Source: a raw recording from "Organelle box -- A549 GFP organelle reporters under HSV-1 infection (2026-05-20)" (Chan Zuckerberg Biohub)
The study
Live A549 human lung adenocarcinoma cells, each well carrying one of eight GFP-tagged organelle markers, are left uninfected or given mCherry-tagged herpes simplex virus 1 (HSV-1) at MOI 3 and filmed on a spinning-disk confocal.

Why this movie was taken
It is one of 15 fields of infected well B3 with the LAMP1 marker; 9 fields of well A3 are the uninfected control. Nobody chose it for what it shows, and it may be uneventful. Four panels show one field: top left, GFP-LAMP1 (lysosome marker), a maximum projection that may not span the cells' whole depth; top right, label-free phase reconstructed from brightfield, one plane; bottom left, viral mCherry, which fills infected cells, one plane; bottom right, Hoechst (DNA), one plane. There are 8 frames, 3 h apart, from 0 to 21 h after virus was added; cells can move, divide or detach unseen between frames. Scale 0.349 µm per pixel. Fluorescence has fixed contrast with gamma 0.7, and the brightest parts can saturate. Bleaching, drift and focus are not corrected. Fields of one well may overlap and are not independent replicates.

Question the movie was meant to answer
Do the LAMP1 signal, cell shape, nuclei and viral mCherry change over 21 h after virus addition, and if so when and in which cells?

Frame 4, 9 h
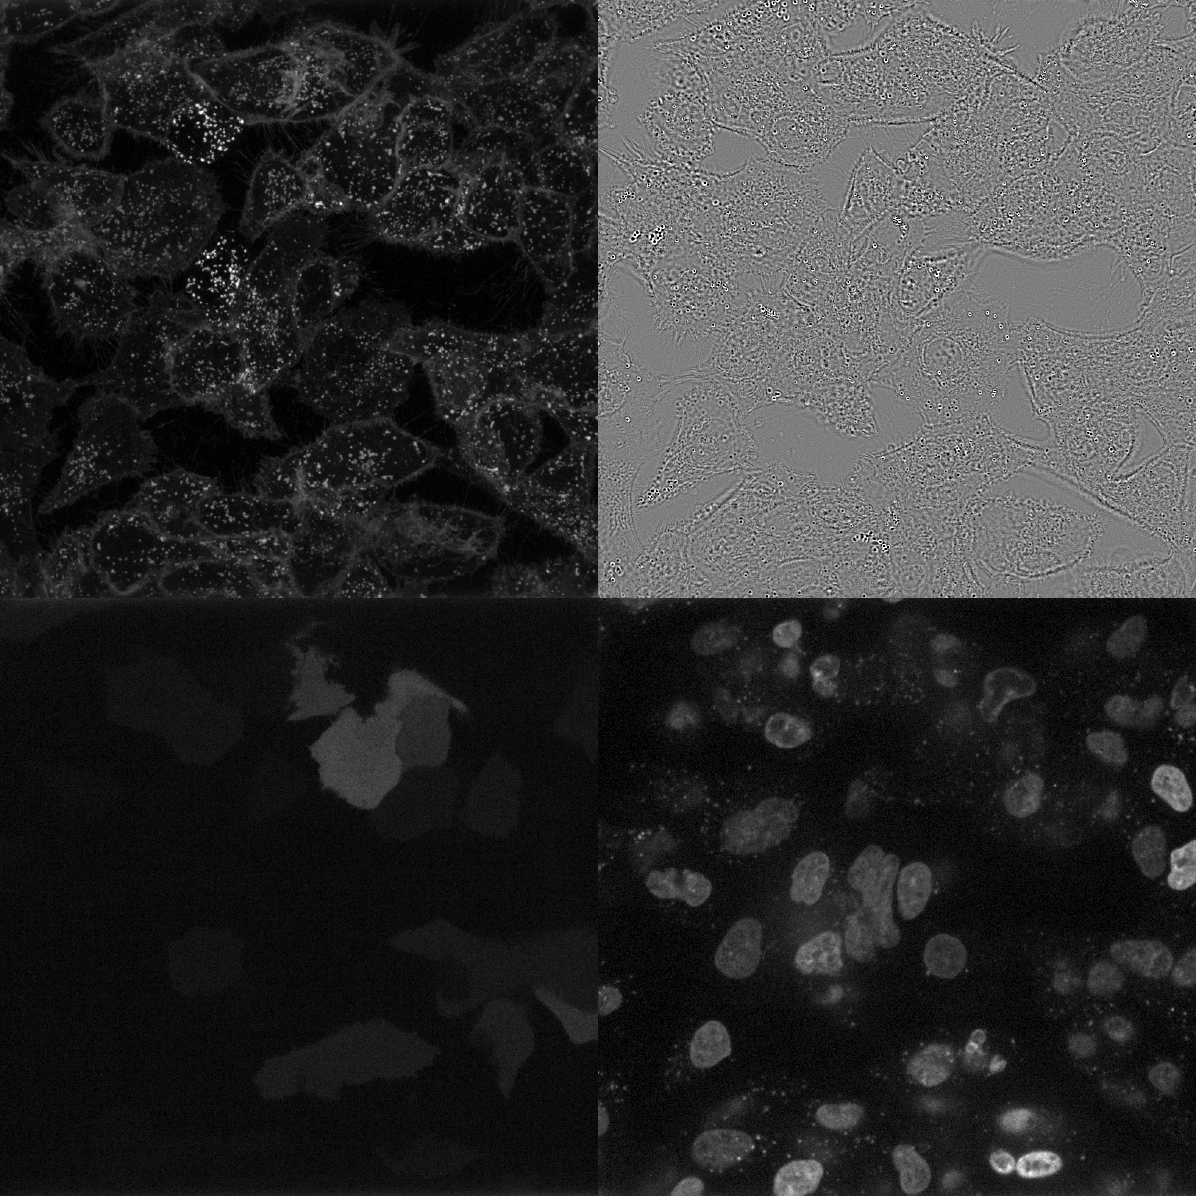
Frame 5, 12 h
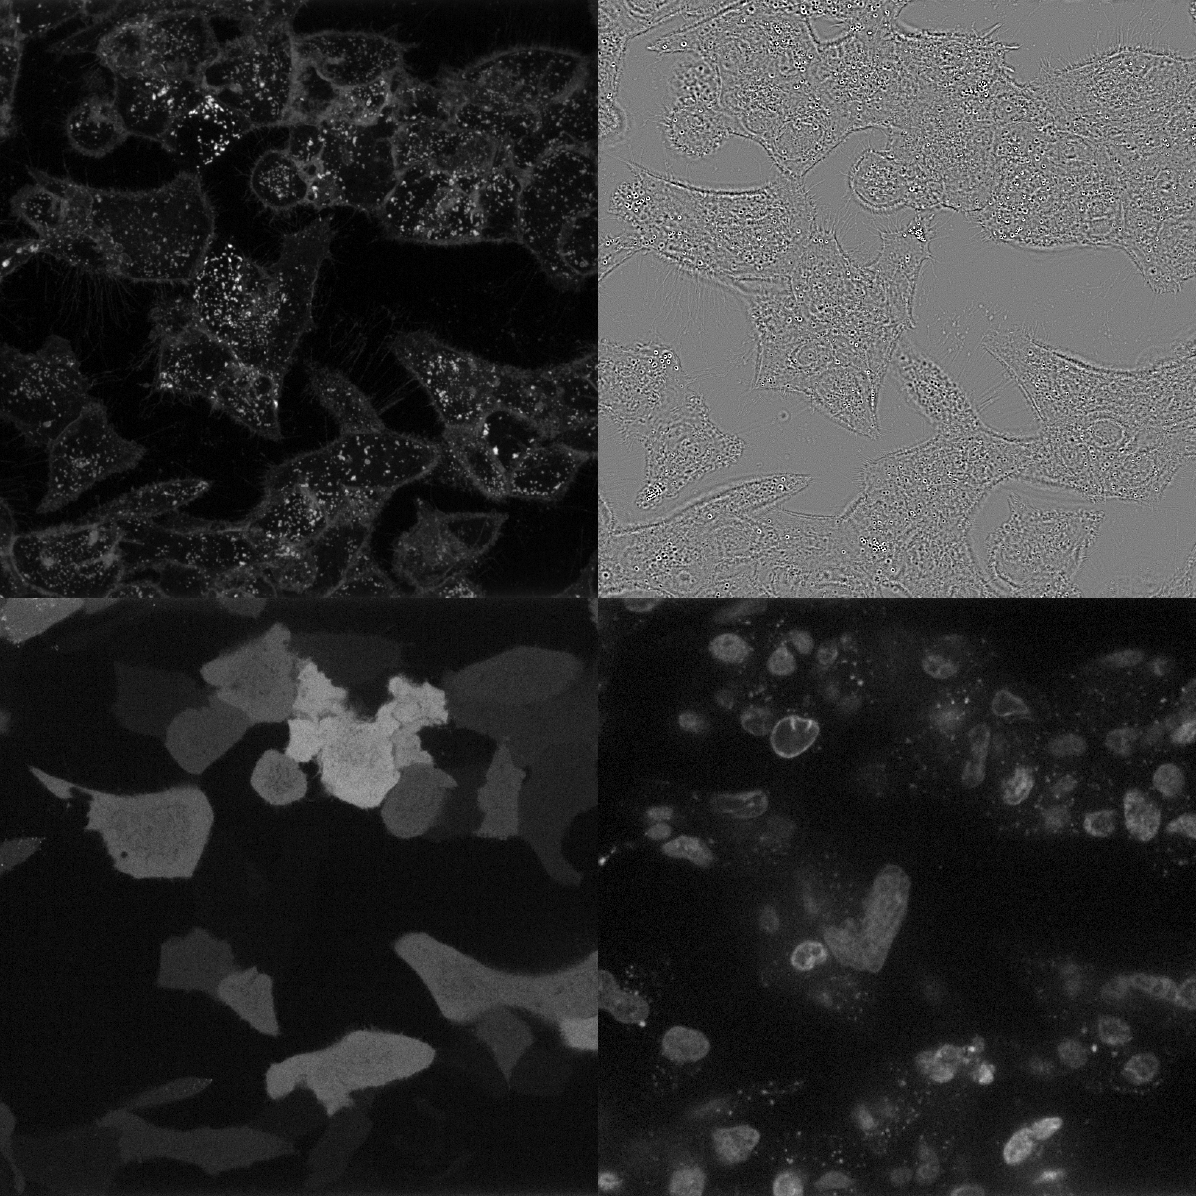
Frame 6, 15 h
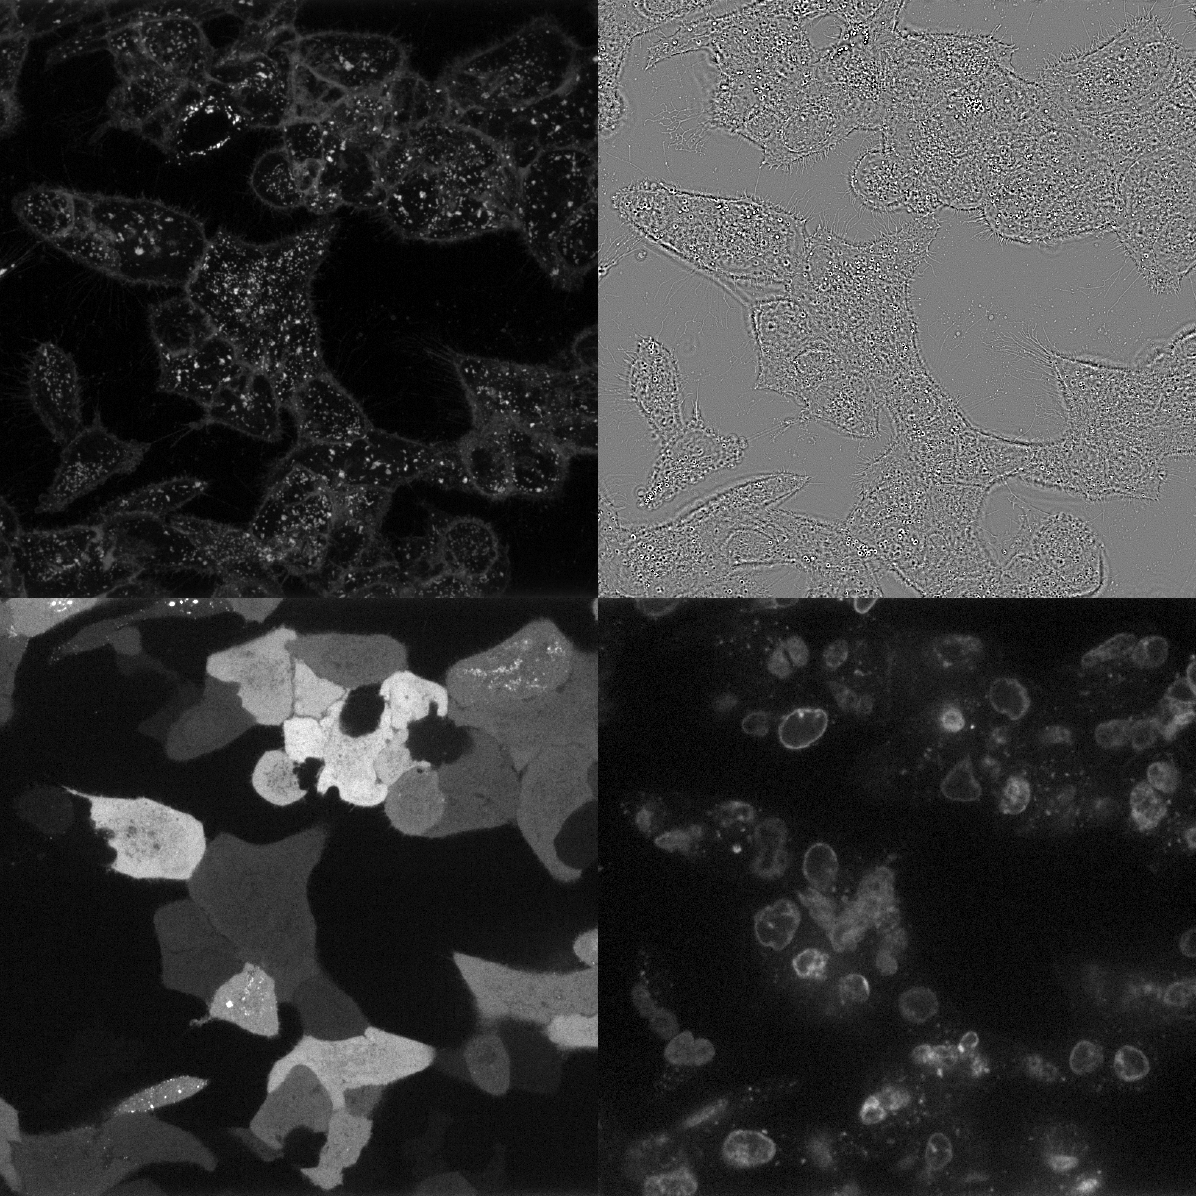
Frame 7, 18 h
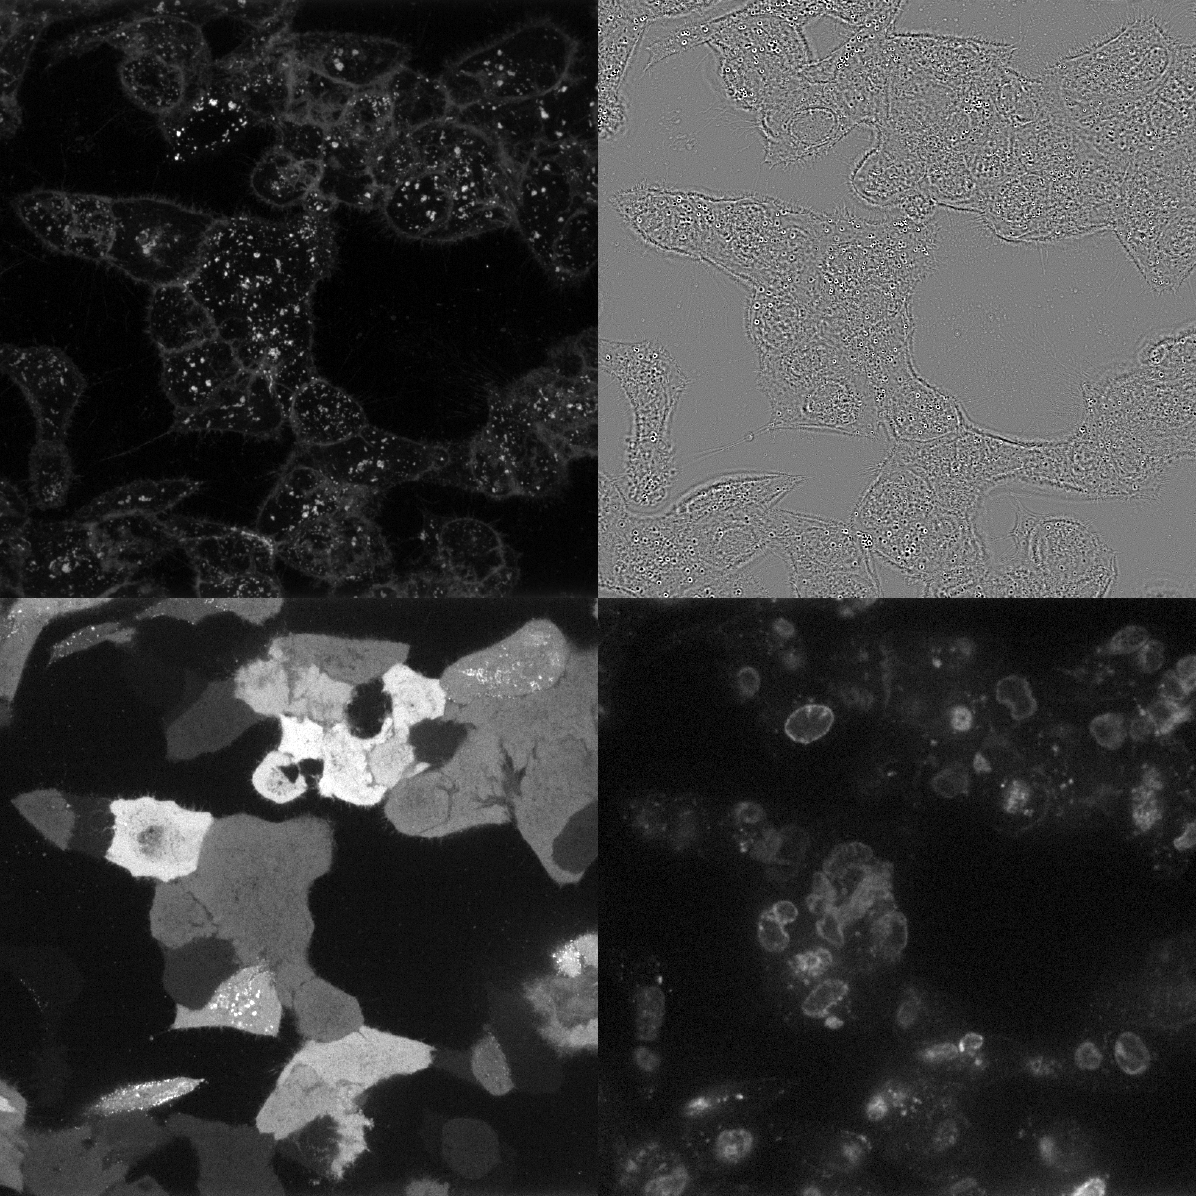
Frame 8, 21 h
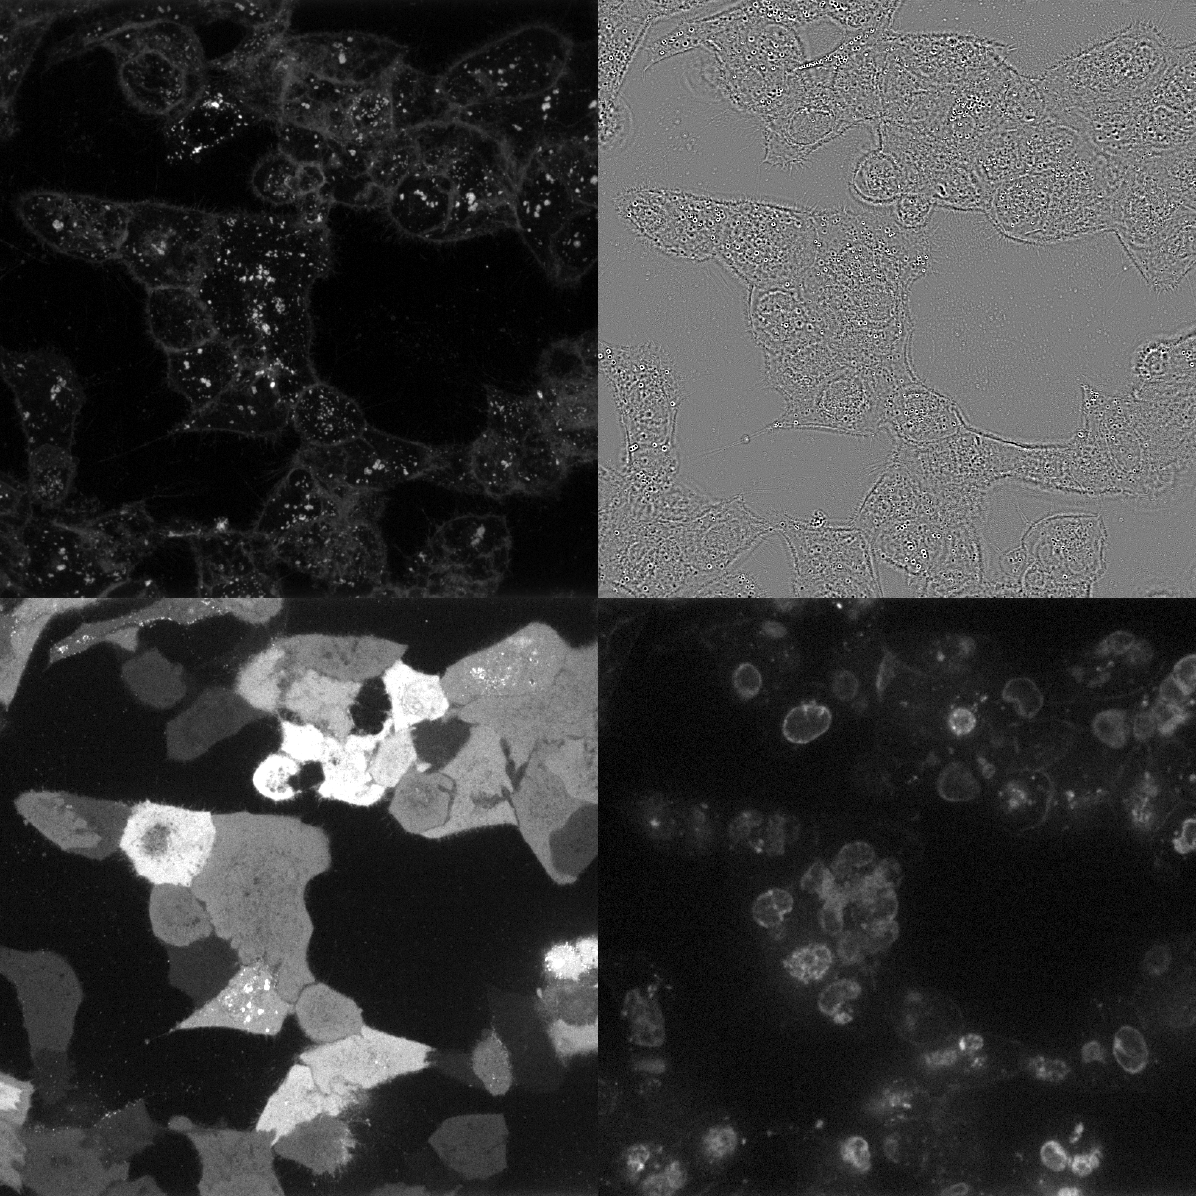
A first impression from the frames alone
Probable cell fusion, with lysosome mixing followed by a rosette of nuclei. Shown: at 12 h the brightest LAMP1 puncta keep to one side of the central group. By 15 h they spread through the whole broad area, mCherry is even with no internal border, and by 18-21 h rimmed nuclear lobes form a compact rosette. Inference: the cytoplasms joined and the nuclei were then drawn together. In other work wild-type HSV-1 rarely fuses cells while syncytial variants do (PMC5962101), so this would be informative about the strain or about A549. One cell spreading over another, or a nucleus that was already multilobed, remains possible.

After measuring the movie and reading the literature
One infected cell probably fuses with giant neighbour
In one place in a herpes-infected lung cell culture, a small cell full of bright lysosomes probably merges with a giant neighbour: the lysosomes spread through the joint area and its nucleus seems to join the clump, but the giant's many-lobed nucleus was there before the virus marker appeared.

The decisive tests of cell fusion, two-label exchange and a z-resolved membrane, could not be run, and no proven fusion was at hand to calibrate the measurements. What follows rests on one event in four infected fields of one well.

At 9 h two cells lie side by side. One is small, packed with bright LAMP1 puncta, with one oval nucleus. The other is broad and has a multilobed nucleus, visible at 6 h, before viral mCherry appears in this group.

The first reader's observation holds. At 12 h, 29 of 34 of the brightest puncta lie on the small cell's side; at 15 h 11 of 32 do. Their median distance from the small cell's nucleus doubles from 28 to 56 px. Another LAMP1-bright infected cell does not disperse its puncta. The brightest class does not grow in number, but a more inclusive threshold rises from 57 to 73, so some brightening of the giant's own lysosomes contributes.

From 15 to 21 h mCherry differs by 5-8% between left and right; 1.3-4.7% of comparable point pairs agree as well at all three times. Toward the lower centre the difference reaches about 20% at 18 h, so the level is only roughly even. At 15 and 18 h no path through the area is as border-like as the three known borders nearby. At 21 h one path comes closer to them.

I think the two cells fused between 9 and 15 h, at about 65%. Fusion, its viral cause and its mechanism are inferred. The LAMP1 panel is a projection, so one cell sliding over the other could make puncta look mixed; this is the main rival at about 20%. Three-hour gaps and single DNA and mCherry planes could also hide a border or swap nuclei. A test for newly gained surface LAMP1 on the small cell was inconclusive.

The claim that nuclei were then drawn together is weaker. Most lobes of the 18-21 h ring can come from the nucleus already lobed at 6 h, and one uninfected giant has a similar cluster. Only the small cell's nucleus plausibly joined.

None of three other infected fields shows an equally clear merger, and neither of two control fields does.

HSV-1 fusion is known: rare in wild type, common in certain variants (PMC5962101). The nearest paper opened, PMC10675736, describes gathered nuclei and limited fusion in fixed Vero cells. Following one A549 event with a lysosome marker is all that is left as new. It says nothing firm about strain or cell line.

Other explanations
1. Giant spreads over or under the small cell, no fusion: about 20%. For: GFP is a projection, so overlap alone can make puncta seem mixed; cells pile up in B_3_11 with patchy mCherry and persistent GFP lines. Against: puncta leave the small cell's nuclear position and there is no second mCherry level in the single plane.
2. One multinucleated cell all along: about 8%. For: a giant of this kind exists in the uninfected well. Against: different diffuse GFP and puncta at 9 h by eye, separate oval nucleus; the rim measurement did not settle it.
3. Small cell's lysosomes dimmed or it left, while the giant's own coarsened: about 7%. For: at threshold 120 the group gains puncta, and the rest of the field gains some at 200. Against: an oval nucleus is still there at 15 h.
4. The rosette is mainly one multilobed or polyploid nucleus with chromatin at the rim: about 70%, compatible with fusion.
5. A third cell, nucleus at (317,292) at 9 h and not found at 12 h, was also absorbed: cannot tell.

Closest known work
Nearest, opened in passages: PMC10675736, two HSV-1 isolates on fixed Vero cells at MOI 0.01; one fuses strongly with nuclei 'closely gathered', the other shows only a small portion of membrane fusion. Same: limited fusion, gathered nuclei. Left as new: following one A549 event over time with a lysosome marker, no more.
PMC5962101 (opened, passages): fusion rarely occurs in HSV-1 infection; gB, gK, UL20 and UL24 variants or salubrinal cause it; mainly Vero, fixed.
PMC13556964 (opened, passages): review of syncytium-forming HSV-1; no A549 match in the passages returned.
PMC12499918 (abstract only): syncytial plaques evolve in Vero.
PMC6199859 (opened, passages): polynucleated A549 giants after staurosporine, not a significant fraction untreated.
PMC5923373 (abstract only): tumour lines contain multinucleated giants.

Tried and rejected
Equal mCherry at one time as proof: rejected; 12-15% of point pairs match at 15 h, and the lower-right neighbour is similar at 21 h with a border. My first cut of 0.07 was slightly tighter than the pair itself by medians (0.077 at 15 h), so it was rerun at 0.08 and 0.15. Rosette as proof: rejected. Rim of diffuse GFP: inconclusive, profiles contaminated by puncta and neighbours. Extra null border paths: unusable, they strayed along outlines. B_3_11 cluster as fusion: rejected. B_3_14 cluster: no merger seen. B_3_8: ambiguous. Saturation: at most 1.4% of mCherry pixels, ROIs well below it. Drift: control cell stays put.

